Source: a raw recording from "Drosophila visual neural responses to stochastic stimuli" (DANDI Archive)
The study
The authors alter ion channel expression in single cell types of the fly's motion-detection circuit, and image living flies viewing visual stimuli, to ask how the timing of excitatory and inhibitory inputs sets the speed tuning of the direction-selective neurons T4 (light edges) and T5 (dark edges).

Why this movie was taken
It is one of many recordings, not chosen for what it shows, and may be uneventful. The fly is female; its label (T4T5_GC6f_TNT) suggests a genetic control carrying a tetanus toxin transgene with no target cell type. T4 and T5 in the optic lobe express GCaMP6f (brighter when calcium rises), imaged by two-photon at 930 nm. Left panel: fluorescence, fixed contrast. Right panel: change from each pixel's 25th percentile in this clip (dF/F, dim pixels damped), black -39.2% to white +510.2%. The clip covers 0 to 59.69 s in 195 frames, each averaging 4 raw frames (about 0.31 s at the stated 13 Hz; the series header says 3 Hz, taken to be an error), from the first 780 of 12762. Frames are smoothed by 1 px and appear already motion-corrected, so black margins or jumps may be artefacts; stripes or uniform flicker are probably stray stimulus light. Stimulus identity and times, scale and orientation are not recorded.

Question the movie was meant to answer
In a control fly, where and when does calcium change in T4 and T5 during a visual stimulus session?

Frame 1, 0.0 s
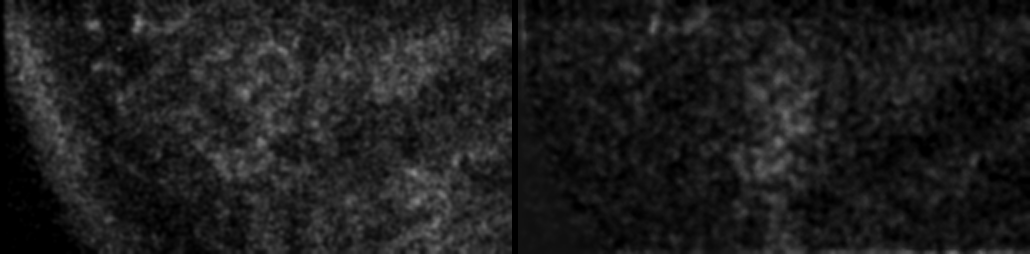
T4 and T5 are the first strongly direction-selective neurons of the fly's motion pathway. From other work, T4 dendrites collect light-edge signals in medulla layer 10 and T5 dendrites collect dark-edge signals in the first lobula layer. Excitatory and inhibitory inputs from neighbouring points in visual space reach each dendrite with different delays, so motion in the preferred direction depolarizes the cell and opens calcium channels. Four subtypes, tuned to four directions, send axons to separate lobula plate layers. The study changes that input timing to test whether it sets speed tuning. This fly probably has no toxin in any cell, so its circuit should respond normally.

At the start, most GCaMP6f-labelled neuropil sits near its low calcium level, with dim, grainy fluorescence in a curved strip at the tissue edge, a central territory and patches on the far side. Only the central territory is modestly raised, as a band along one axis of the neuropil. A restricted band would suit axon terminals of one or a few lobula plate layers, either mildly driven or falling back from earlier activity, but layer identity is a guess and one frame gives no direction of change. The close-up region shows no clear response, only faint specks close to noise.

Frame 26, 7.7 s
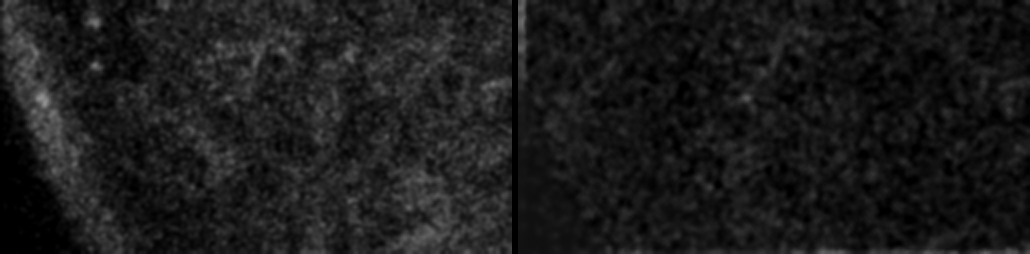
The T4/T5 neuropil settles to low calcium over the first few seconds, so the opening band was probably the tail of a response rather than the onset of one. The band loses about half its dF/F within 0.3 s. The tissue around it instead rises modestly together, peaks near 1.2 s and is low again by about 3.5 s. That return fits depolarization ending, calcium channels closing, and pumps and exchangers clearing calcium while GCaMP6f releases it. Two other control flies also start bright and settle within 2 to 4 s, so the start of the recording or its screen is a likely but unconfirmed trigger.

No ordered response follows. One small spot beside the central territory brightens from 4.9 s, is strongest at 5.8 s and has nearly gone by 7.1 s, and thin processes appear and vanish elsewhere. These could be single terminals or neurites active briefly, though slight brain movement through the focal plane could do the same.

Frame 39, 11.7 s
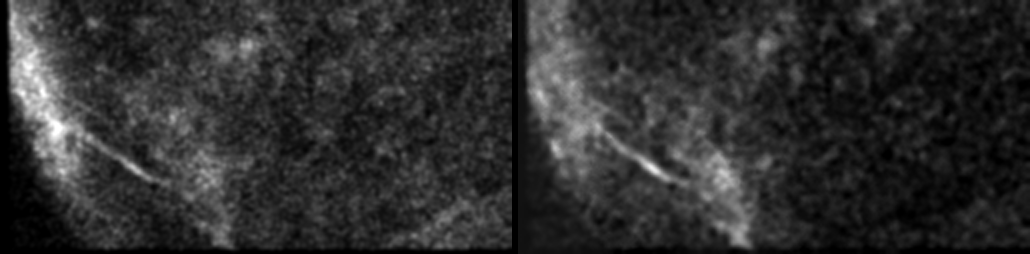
T4/T5 neurites now show two clear calcium responses in succession. In the first, a curved band at the far side of the neuropil, opposite the edge strip, brightens from 8.3 s and is strongest at 8.6 to 8.9 s. It fades as compact, terminal-like spots light nearer the centre at 9.5 to 10.2 s, and these are weak by 10.8 s.

The second response starts beside the strip. A small cluster is active at 11.1 s and grows into a loop-shaped group at 11.4 s. By 11.7 s one end of the strip, a patch farther from it and a thin, straight neurite between them are all strongly active. Two small labelled landmarks beside the strip hold their place and brightness, so calcium entry explains this better than brain movement. The strip could be T4 dendrites of medulla layer 10, and the neurite an axon leaving them, but that is a guess. Another control fly responds at the same moment near its strip, also with thin neurites active, so a visual stimulus is the likely driver. An edge entering the retinotopic map would act this way.

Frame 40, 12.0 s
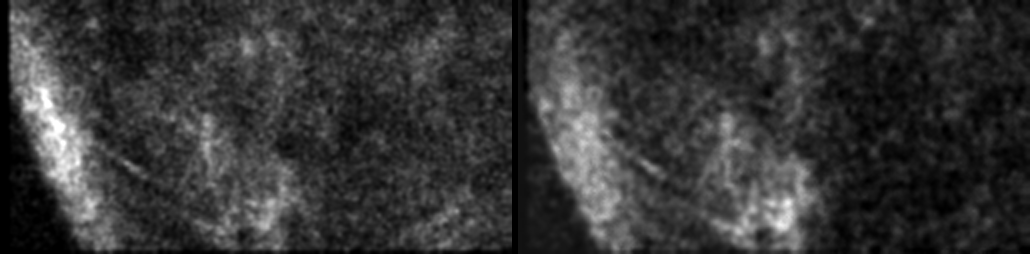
The response is now sweeping through the T4/T5 arbor, each stretch of neuropil handing activity to the next. Within 0.3 s the strongest stretch of the edge strip moves along the margin by more than a quarter of its visible length. The straight neurite loses about half its signal. The active patch beyond it gives way to branched processes and a cluster of bright, bouton-like spots farther from the strip. An edge crossing the retinotopic map would recruit neighbouring columns in this way, in the strip and in the central neuropil together, and GCaMP6f rises quickly enough to follow it.

Brain movement explains little of this, because the strip's outer border and the small landmarks beside it barely shift. A slight change of depth cannot be excluded, since one plane is imaged and the tissue has little calcium-independent signal. If the strip holds T4 dendrites, as guessed, then dendrites and axon terminals are being driven in parallel. The territory on the far side of the centre stays near its low level, so the drive is local at any instant.

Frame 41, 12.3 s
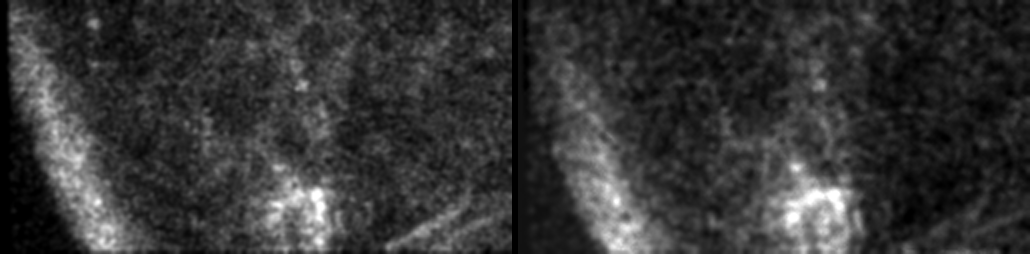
The wave of T4/T5 activity continues in the same direction through both neuropils. Within 0.3 s the strip's peak slides on to the far end of its visible length while its starting end dims, and the straight neurite returns nearly to rest. Each stretch thus admits calcium for only a fraction of a second before channels close and calcium is cleared, as expected if an edge passes each receptive field in turn.

In the central neuropil the activity moves farther from the strip and becomes an arch of swellings around a dimmer core, with one separate spot nearby. The swellings are probably axon terminals of neighbouring columns. The dim core could be unlabelled partner neurites, a trachea or terminals of a subtype not driven by this direction. The landmarks beside the strip stay in place, so movement contributes little. Two thin, parallel neurites on the far side are visible with little dF/F, so they are near their usual brightness, and activity has not yet reached that side.

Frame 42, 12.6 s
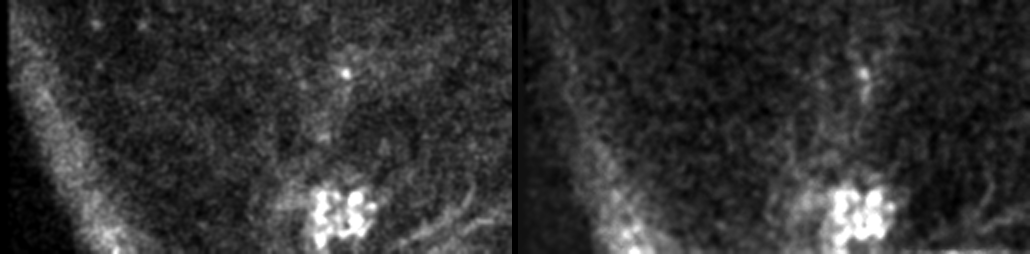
A compact group of T4/T5 swellings is now the brightest structure in the field, most simply because the moving drive has reached their columns and calcium is entering their terminals. Within 0.3 s the arch gives way to several rounded, bouton-like spots separated by dark gaps, with dF/F near the top of the range. In the edge strip only the far end is still active and the stretches behind it have dimmed. Neither stray stimulus light nor a neuropil-wide response would do that.

The brightest spots lie on the far side of the old arch, in tissue that was dark, while the arch's near side fades. Neighbouring retinotopic terminals recruited in turn would give this order. The far-side neurites change a little, one now showing a curved branch, so a small shift in depth may add detail. However, the landmarks beside the strip move by less than a tenth of the strip's thickness. A lone spot near the centre also brightens, possibly a terminal in another part of the same map.

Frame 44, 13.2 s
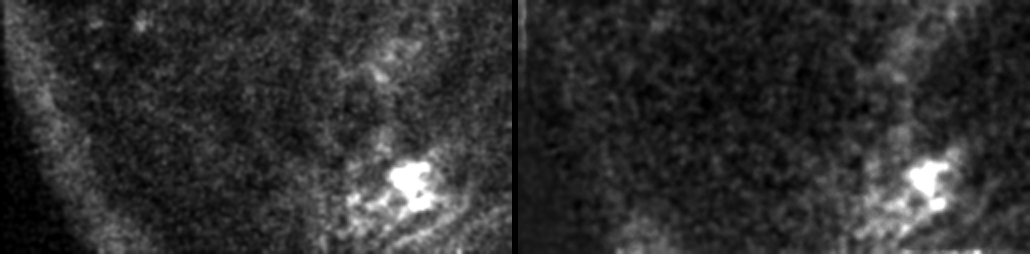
T4/T5 terminals continue to be recruited in turn across the neuropil, each losing calcium as its neighbour gains it. At 12.9 s the side of the bouton cluster nearest the edge strip has faded while swellings farther from the strip brighten. By 13.2 s the peak has moved farther the same way, leaving fainter terminals behind. Near the centre, a patch beyond the lone spot brightens at 12.9 s, and the spot itself has largely faded by 13.2 s, so two separate groups advance in the same direction.

The two faint spots beyond the strip and the far-side neurites stay almost in place, so the advance belongs to the activity and not to the tissue. The strip dims too and is active only at its far end, as if the drive were leaving its visible part. An edge crossing the retinotopic map is the likely driver. Its direction is unrecorded, but a second control fly shows a similar advance at the same time in the session, which spontaneous activity would not do.

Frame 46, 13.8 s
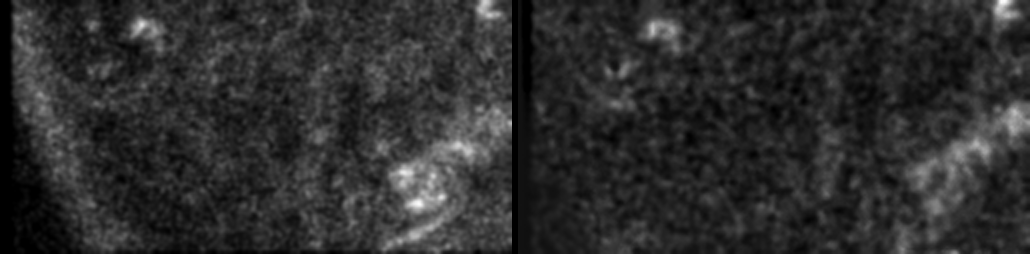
The bright T4/T5 terminals are now losing calcium where they sit, while neighbours farther from the edge strip become active. At 13.5 s the main cluster keeps much of its arrangement but dims, and a chain of swellings lights beyond it. By 13.8 s the cluster's dF/F has dropped steeply, leaving a faint ring of swellings, and the active band reaches the far limit of the view. Fading in place fits channel closure and calcium clearance, and GCaMP6f can decay this quickly.

The second group's patch near the centre has gone by 13.5 s, and a compact spot farther out brightens by 13.8 s, so both groups still advance the same way. The activity has taken about 3 s to cross from the strip to the far limit, and each site is strongly active for only about 0.6 s, so a moving edge sweeping the retinotopic map remains the likely driver. A separate spot beside the strip also brightens after the wave has passed; it may be a terminal with a different preference.

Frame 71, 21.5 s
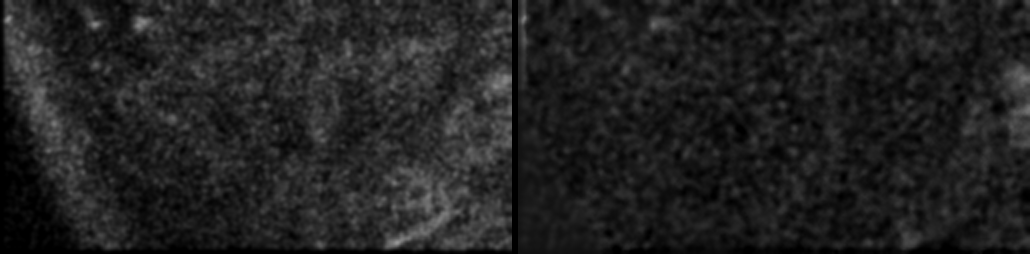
The T4/T5 terminals have mostly returned to low calcium, so the strong response was brief rather than sustained. The active band loses most of its dF/F by 15.1 s, consistent with closed channels and calcium clearance once drive ends.

The far limit of the view does not fall fully silent. Its terminals stay moderately raised, and compact swellings there become bright at 18.2 to 18.8 s, dim through 19.1 s and are weak by 20.3 s, then are faintly raised at 21.5 s. No order runs through the rest of the neuropil, so a second stimulus pass is unlikely. A steady screen level left by the first stimulus could sustain drive to these cells, or they could be spontaneously active, and the movie cannot tell which.

The spot beside the edge strip fades, returns most strongly at 16.6 s with thin processes nearby, then shrinks, so one terminal or a few probably respond repeatedly. The far-side neurite comes and goes with little dF/F, through small changes in focus or resting calcium.

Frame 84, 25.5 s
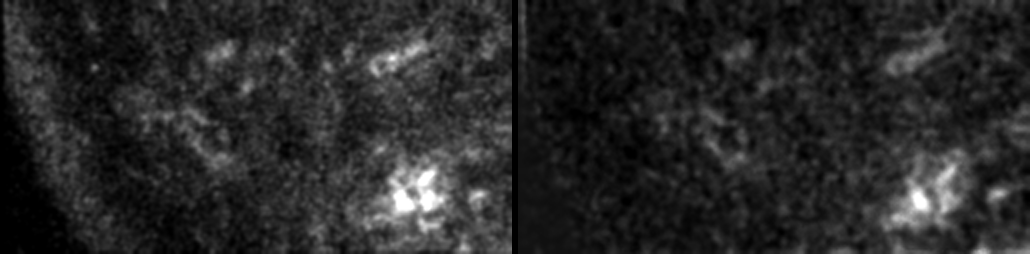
T4/T5 neurites and terminals are being recruited in order again, moving away from the edge strip as in the sweep near 13 s and through much the same tissue. A small spot beside the strip brightens at 22.8 s and peaks sharply at 23.4 s, probably one terminal or a few admitting calcium. By 23.7 s a slanting, looped band of neurites beside it is active, and the band moves nearer the centre at 24.0 to 24.3 s as the spot fades. By 24.9 s the activity has moved farther out, and by 25.5 s it is concentrated in a bright group of swellings, while the tissue it just crossed has dimmed. An elongated patch on the other side of the far neuropil also brightens.

The edge strip itself stays near low calcium this time, unlike in the first sweep. If the strip holds T4 dendrites, an edge of the opposite contrast, driving mainly T5, could explain that, but this is a guess. Another control fly shows a second, weaker outward sweep at the same time, so a repeated stimulus is likely. The landmarks beside the strip move little, so calcium entry dominates.

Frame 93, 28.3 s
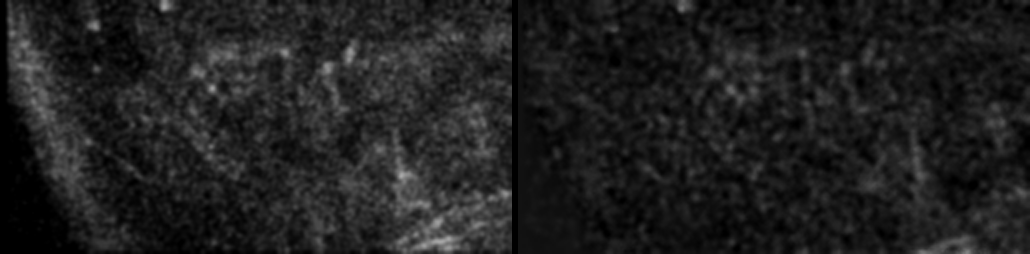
The second T4/T5 response ends quickly, and the far neuropil returns to low calcium. At 25.8 s the swellings farthest from the edge strip are still strongly active, and their signal spreads a little farther outward by 26.2 s, completing a crossing that took about 3 s. By 26.5 s almost all of that dF/F has gone, leaving a diffuse haze and a short active streak at the limit of the view, and by 27.1 s this too is near noise. Channel closure and calcium clearance explain the speed.

A straight neurite becomes visible where the swellings were, and a bundle of parallel fibres, possibly axons, appears by 27.1 s with mostly low dF/F. The tissue steps sideways near 26.5 s by about a tenth of the strip's thickness, so a small change of plane may have exposed them. They could also have been hidden by the brighter swellings. A thin process beside the strip is clearest at 27.7 s, then fades, through either weak calcium or small movement. No new sweep begins.

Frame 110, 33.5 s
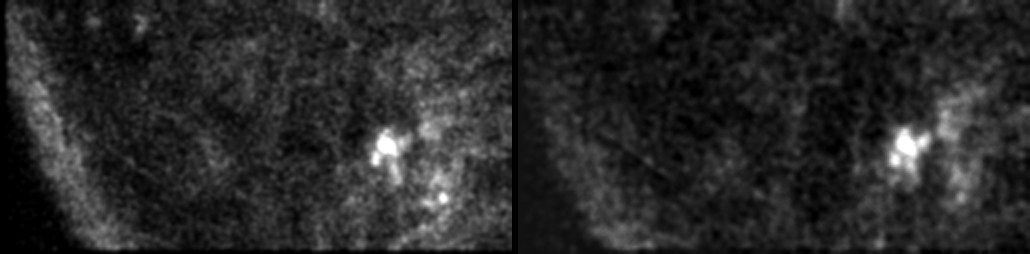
A new wave of T4/T5 activity has entered from the far side of the neuropil after about five quiet seconds, and it is moving toward the edge strip, opposite to the two earlier sweeps. The arbors are near baseline at 32.6 s. At 32.9 s terminals at the far limit of the view become strongly active. By 33.2 s the activity is a long, slanting chain of swellings reaching inward, and by 33.5 s its leading end is a compact, bouton-like group nearer the centre, with a weaker, irregular band left behind it. GCaMP6f can rise this fast.

The order is that of an edge crossing the retinotopic map in the reverse direction, and another control fly shows a reversed sweep starting within a second of this one. The strip also gains modest dF/F along its inner margin. Landmarks beside the strip stay close to their usual place but look slightly dimmer, so a small change of depth may contribute. Before the wave, a neurite beside the strip and a patch nearer the centre brighten weakly at 30.8 s and are dim by 31.7 s.

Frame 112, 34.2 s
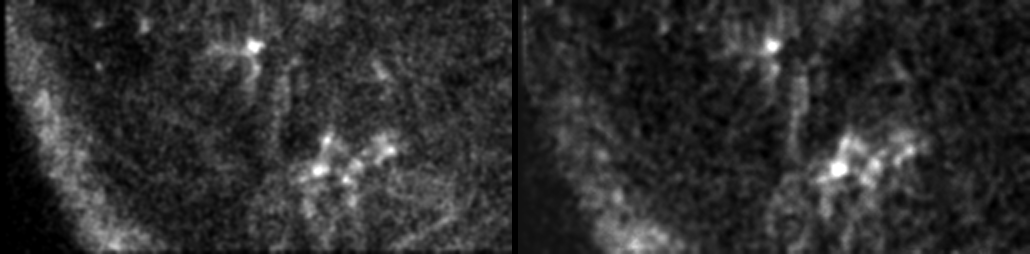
The reversed sweep continues toward the edge strip, with each T4/T5 group falling silent as the next lights. At 33.8 s the main swelling is still strongly active while a forked set of thin neurites lights on its strip-facing side. By 34.2 s that swelling has lost most of its dF/F, the fork has faded, and a chain of smaller bouton-like spots is active, brightest at the end nearest the strip. Together with the entry from the far limit since 32.9 s, this makes at least five successive steps in one direction, so an edge moving the other way across the retinotopic map is well supported. A differently tuned subtype is probably answering it.

A separate spot nearer the centre brightens in place over both steps, along with its side branches, which favours calcium entry there, perhaps in another part of the map. The strip's signal grows toward one end of its visible length, the end where the first sweep left it. Landmarks beside the strip hardly shift, so movement explains little, although a small change of depth could add fine processes.

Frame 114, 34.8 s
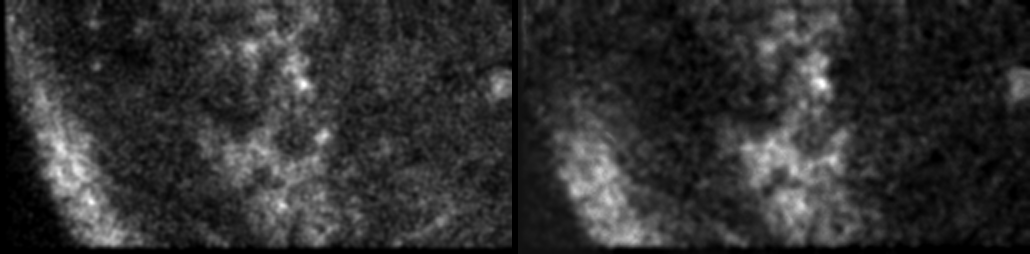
The wave has now reached the central T4/T5 neuropil and is entering the edge strip. At 34.5 s the main group is still strongly active and has shifted a little farther toward the strip. By 34.8 s its sharp, bouton-like spots have given way to a diffuse band through the centre, while the far neuropil behind it is dark. The strip becomes strongly active at the end where the first sweep left it, and by 34.8 s its peak has begun to move back along the margin. Strip and central neuropil thus change together again, as two copies of one retinotopic map would if the same edge crossed both.

The landmarks beside the strip keep their place and contrast, so calcium entry is the main cause. The diffuse band could be many weakly driven terminals rather than a few strong ones. The spot nearer the centre fades by 34.8 s as a neighbour slightly farther from the strip brightens in place, so this second group does not follow the main direction and may belong to another layer. A rounded structure, possibly a cell body or an active terminal group, also appears at the far limit.

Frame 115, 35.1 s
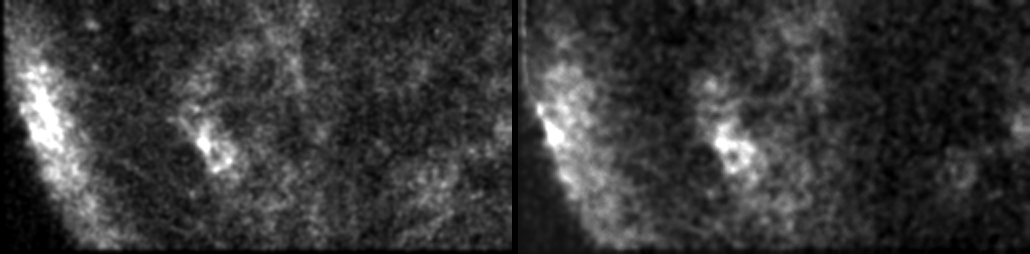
The reversed sweep runs on through both T4/T5 territories. Within 0.3 s the strip's brightest stretch moves another fifth of its visible length along the margin, in the direction opposite to the first sweep. The central band loses most of its signal, including the neighbour that had brightened by 34.8 s, while a ring of swellings around a dim core becomes bright on the band's strip-facing side. Terminals of successive columns gaining and losing calcium would do this, and the position continues the strip-ward advance seen since 32.9 s.

The strip's dF/F is highest at its very border. Tissue there moves outward slightly, by less than a tenth of the strip's thickness, and a near-empty baseline outside the border inflates dF/F, so that rim is partly displacement. The same small shift cannot carry activity along the strip or across the centre. The rounded structure at the far limit fades, and weak signal appears in the far neuropil behind the wave.

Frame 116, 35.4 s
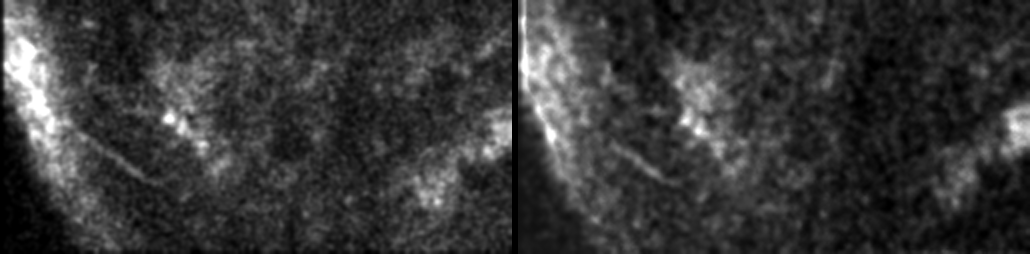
The wave of T4/T5 activity nears the end of its path beside the edge strip. The strip's peak slides farther along the margin, and a thin, straight neurite between the strip and the centre becomes active as it passes. The same neurite was brightest at 11.7 s, when the first sweep lit almost the same stretch of strip while travelling the other way. A process that lights each time the wave reaches its stretch of the map is probably an axon or other neurite of those columns filling with calcium. Another control fly also lights thin neurites beside its strip during both sweeps.

The ring of swellings breaks into a row of smaller, bouton-like spots with a diffuse patch beside them, all nearer the strip. The brain does shift toward the margin at this moment, by about a tenth of the strip's thickness, so the rim of the strip is partly displacement, but the advance along it is several times larger. Two patches on the far side brighten together, well behind the wave, so they are probably a separate response.

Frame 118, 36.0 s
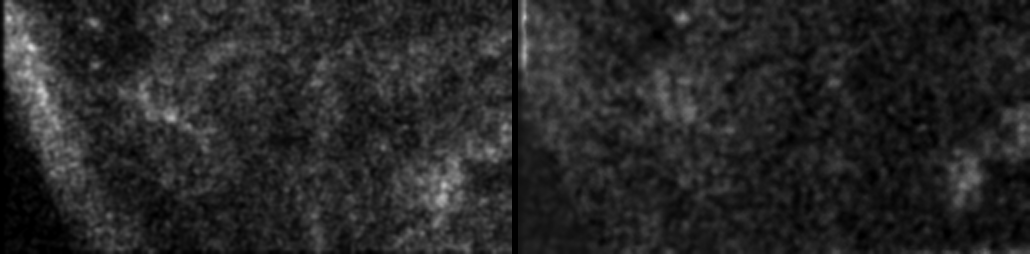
The reversed sweep is ending as T4/T5 dendrites and terminals lose calcium. By 35.7 s the edge strip has lost much of its dF/F, its last activity lies at the end where the first sweep began, and the straight neurite is fading; by 36.0 s the neurite is gone. The row of bouton-like spots near the centre also dims steeply, yet its brightest spot stays almost in place, as closed channels and calcium clearance predict. The tissue, displaced slightly at 35.4 s, is back by 35.7 s, which explains the border's small retreat.

This crossing took about 3 s, like the outward ones, but lit largely different sites in the central and far neuropil. Opposite motion therefore probably drives a different subtype. In other work, front-to-back and back-to-front cells end in adjacent lobula plate layers (PMC5582866), but which layers lie here is unknown.

The two far-side patches follow a different course: the one nearer the centre becomes stronger and more compact at 35.7 s while the central group fades, and both weaken by 36.0 s. That delay suggests a separate, briefly active group of terminals.

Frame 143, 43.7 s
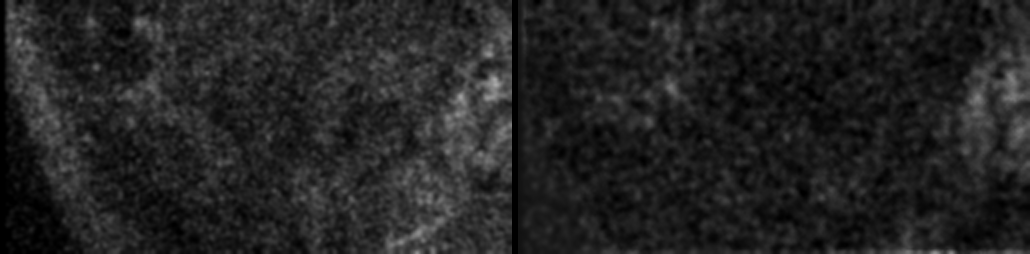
The far-side T4/T5 arbors are active in repeated, brief episodes while the rest of the neuropil and the edge strip stay near low calcium. Far-side swellings are raised at 37.2 s, weaker by 38.5 s, brighter as two separate groups at 40.0 s, lower at 41.2 s, and raised again at 41.8 s. The strongest episode is at 43.1 s, and by 43.7 s the activity is concentrated in the far neuropil, split by a dark gap. Between episodes the signal dips but seldom reaches its quietest level.

The same groups brighten again and again without the activity travelling, so this is not another sweep. Calcium entry followed by clearance within about a second fits each episode, and the far limit behaved in a similar way after the first sweep. A sustained screen level after the edge has passed could keep these cells near threshold, or they could be spontaneously active. A weak central patch appears near 41.2 s and another at 42.5 s, but neither leads anywhere. The strip's border holds steady, while the straight far-side neurite comes and goes, so small focus shifts still contribute.

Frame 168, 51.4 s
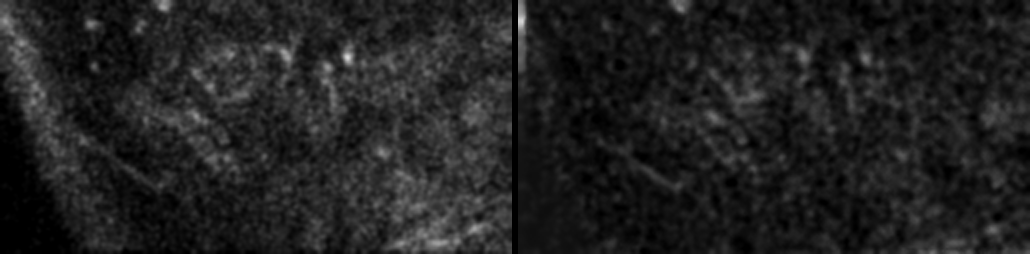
T4/T5 terminals are recruited toward the edge strip in a second reversed sweep, and then fall silent. After the far neuropil quietens at 44.9 s, activity enters at the far limit at 45.2 s. A band with one bright swelling is active by 45.5 to 46.2 s, and weaker patches follow nearer the centre at 46.8 and 47.1 s. A bright cluster then responds nearer the strip at 47.4 s, its peak moving to the strip-facing end by 48.0 s. The crossing takes about 3 s and uses many of the sites of the sweep near 34 s. Another control fly shows a strip-ward sweep at the same time, so an edge reversing across the retinotopic map, exciting the same subtype as before, is likely.

The strip stays almost silent, as in the second outward sweep, so this edge probably drives a different part of the population. The landmarks beside the strip barely move. The cluster dims from 48.3 s and fades gradually, weaker traces persisting past 50 s. Far-side spots are bright at 48.3 to 49.8 s and then fade, while fine branched neurites and, by 51.4 s, the straight neurite are visible with low dF/F.

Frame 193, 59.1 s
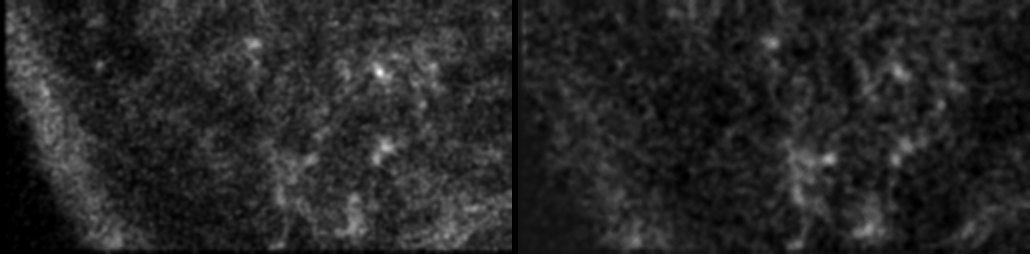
T4/T5 terminals become active again after several quiet seconds, probably through calcium entry into scattered groups. A small cluster near the centre responds briefly at 52.6 s as the fine branches drop out, and most of the neuropil is near low calcium by 53.8 s. Only weak patches follow, until a spot at the far limit and a nearby bundle of fibres brighten at 56.6 s.

Activity then builds inward. By 57.8 s modest rises appear in the strip, the straight neurite, the far fibres and a central patch. By 59.1 s the central patch has strengthened into branched, bouton-like swellings, a bright far-side spot has stayed in place since 57.8 s, and the far fibres dim. The loose order from far limit to scattered spots repeats the response at 8.3 to 10.5 s, and several of the same sites light. One other control fly also brightens at about both times, so a recurring stimulus step is a better explanation than chance. The straight neurite fades, but the landmarks beside the strip move by less than a tenth of the strip's thickness, so a new focal plane explains little of it. The pattern is sparse and does not form a continuous front, so a moving edge is not established here.

